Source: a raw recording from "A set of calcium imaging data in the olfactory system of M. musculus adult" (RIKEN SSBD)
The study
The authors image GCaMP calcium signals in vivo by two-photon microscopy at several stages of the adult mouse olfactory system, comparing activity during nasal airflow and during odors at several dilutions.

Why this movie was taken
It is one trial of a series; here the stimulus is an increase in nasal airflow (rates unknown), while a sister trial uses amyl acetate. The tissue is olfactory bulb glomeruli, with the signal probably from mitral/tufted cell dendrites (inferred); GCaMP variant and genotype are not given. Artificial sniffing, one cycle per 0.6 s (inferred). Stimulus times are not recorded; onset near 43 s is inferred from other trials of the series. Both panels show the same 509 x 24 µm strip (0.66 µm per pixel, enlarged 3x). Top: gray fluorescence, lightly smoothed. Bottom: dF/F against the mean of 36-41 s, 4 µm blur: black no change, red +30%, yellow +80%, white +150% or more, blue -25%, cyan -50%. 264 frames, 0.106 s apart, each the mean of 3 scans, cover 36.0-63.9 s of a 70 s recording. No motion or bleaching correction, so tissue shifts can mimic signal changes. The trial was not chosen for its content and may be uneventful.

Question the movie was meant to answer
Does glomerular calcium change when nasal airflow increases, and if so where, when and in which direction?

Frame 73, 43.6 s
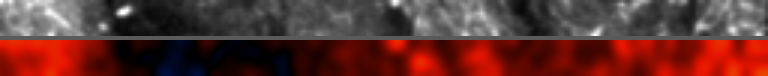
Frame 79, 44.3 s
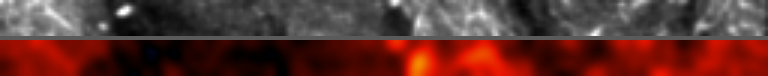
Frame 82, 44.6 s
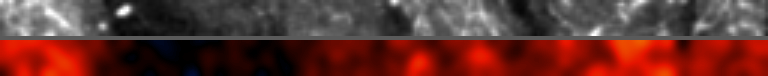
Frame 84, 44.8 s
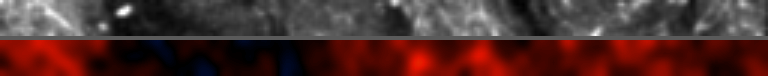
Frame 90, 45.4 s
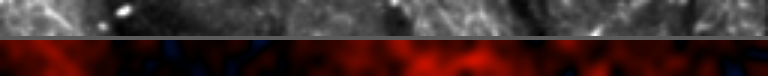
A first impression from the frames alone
Stronger flow recruits a late-phase glomerulus that ordinary sniffs barely drive. Seen: it has little sniff rhythm before 43 s, then fills about 0.2-0.4 s after the early-phase glomeruli, sags while they peak, and keeps firing late until 55.2 s, long after the far-end glomerulus has faded. At 50.3 s it jumps in one frame as the neighbour empties. Known: mitral and tufted populations can prefer different sniff phases. Inference: flow strength may be read by which phase is occupied, through a high-threshold receptor population, exhalation-phase input, or release from inhibition imposed by the early glomeruli.

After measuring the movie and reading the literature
Stronger airflow wakes a late-phase smell relay
In one recording from one mouse, when nasal airflow apparently rose, one of four measured smell-processing units that had barely followed the sniff rhythm became active about half a sniff out of step with two steady units, and a fourth unit moved from late to early in the sniff; the cause is untested.

First the limits: this is one airflow trial, with stimulus timing inferred, no repeat, no flow trace and no clean-air control. What follows is seen in four regions of one strip; its cause is untested.

Each sniff moves air across the nose, and olfactory bulb glomeruli follow it at their own phase. The reader claimed that stronger flow recruits a central glomerulus late in the sniff. Before 43 s it hardly follows the 0.6 s cycle (1.6% dF/F, near the noise ceiling; the left region gives 8.8%). At the step it half-rises 0.14-0.22 s after the others and then oscillates opposite the left region in 4/4 early and 15/15 later cycles. The later correlation is -0.68 (p < 0.001); the first 2.5 s alone fail that test (p 0.35). The late result survives three filters and shifted regions (14-15/15), and ends with the step. Two corrections: the onset delay is shorter than stated, and two other regions also stay raised.

The reader missed a second event. The far-end region is late at rest (11/11), early at the step (0/4 antiphase), mostly early afterwards (5/15 antiphase) and late again at the end (11/11). Two of four regions keep their phase.

Shift, saturation, spot and gap controls do not explain this. Averaging three scans blurs timing by about a frame, and the thin strip samples part of each glomerulus, but neither would make a step-gated, bounded opposite rhythm. Axial motion is excluded only indirectly.

In the one sister trial, amyl acetate, the resting phases repeat. The central region responds up to +111%, but is opposite the left in only 0/4 and 4/15 cycles (7/15 at its centre). Its phase therefore differs between these two trials.

Inferred: airflow-driven activity shaped by glomerulus-specific inhibition, either late bursts or tonic drive cut at the early phase. Threshold, exhalation input and late axons are not separable, and trace odor in faster air remains possible because this region is the most odor-responsive. A simple code in which stronger flow means later phase is contradicted by the far-end region.

The source, probably Iwata et al. 2017, was not opened. A later paper summarises it as flow changing amplitude, not phase; two regions obey, two do not. The nearest paper I opened found that raising clean-air flow altered 55.6% of rat mitral patterns without a significant population phase shift. What is left as new is a before-during-after phase change in identified glomerular regions, on a count of one trial.

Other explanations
1. Trace odor carried by stronger flow (~20%). For: C is the most amyl-acetate-responsive region; trial order unknown. Against: C's phase differs from the odor trial by ~220 ms; L rises with flow but falls with odor. A weaker dose or another odor could still give a late phase; not excluded.

2. Late sensory-axon input (~15%). For: axon and glutamate latencies differ between glomeruli (PMC8059884). Against: onset delay (0.14-0.22 s) is shorter than the phase lag, but 0.106 s frames and GCaMP kinetics blur this. Untestable here.

3. Motion, focus, crosstalk (<3%). Against: shift predictions; spot and gap; L rhythm equal at baseline (8.8%) and late (9.3%) while C is antiphase only during flow. Axial motion is excluded only indirectly.

4. Averaging and display (~2%). Averaging 3 scans (0.106 s) blurs timing by about a frame and could alias heartbeat near 7.8 Hz, but an alias would have to stay locked to the sniff and be switched by the step. The spatial smoothing shown cannot create a block with opposite phase. A 24 µm strip samples only part of each glomerulus, and the 36-64 s excerpt hides earlier baseline.

5. Irregular transients of C (<3%): they exist (36.2 s) but do not give 15/15 cycles.

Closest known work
Nearest opened: PMC3027679 (passages). Rat mitral units in deodorized air; 55.6% of spontaneous patterns changed when flow rose, no significant population phase shift. Same: clean flow alone changes some units' patterns. Left as new: within one trial, phases of four identified glomerular regions before, during and after the step, one recruited in antiphase and one reversing.

Iwata et al 2017 (no PMC id; NOT opened): probably the same data; its reported phase stability is obeyed by L and R1, not by C and R2.

PMC12506969 (opened, passages): airflow discrimination; summarises Iwata; no glomerular phase recruitment in passages read.

PMC7378796 (opened, passages): mitral and tufted cells prefer different sniff phases; no flow step.

PMC6597857 (opened, passages): clean inhalation suppresses 21/231 superficial tufted cells; flow constant.

PMC8059884 (opened, passages): glomerulus-specific glutamate latencies; no flow step in passages read.

PMC13116878 (opened, passages): basal map depends on airflow; no phase in passages read.

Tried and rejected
Rejected as causes: shift, saturation, crosstalk; detrending or ROI choice (three filters, ROI variants); slow transients. Kept as going against or limiting the reading: onset-window tests not significant for C (p 0.35) or R2 (p 0.17); R2 post vs R1 p 0.14; R2 is antiphase in 5/15 late cycles; C baseline not zero and in phase with L (r 0.44, p 0.006); under odor C's centre is antiphase in 7/15; L and R1 persist too; onset delay shorter than claimed. Calling C's change a phase reversal was rejected: its baseline is at the noise ceiling. Not run because impossible here: repeats, flow trace, clean air control, axons.

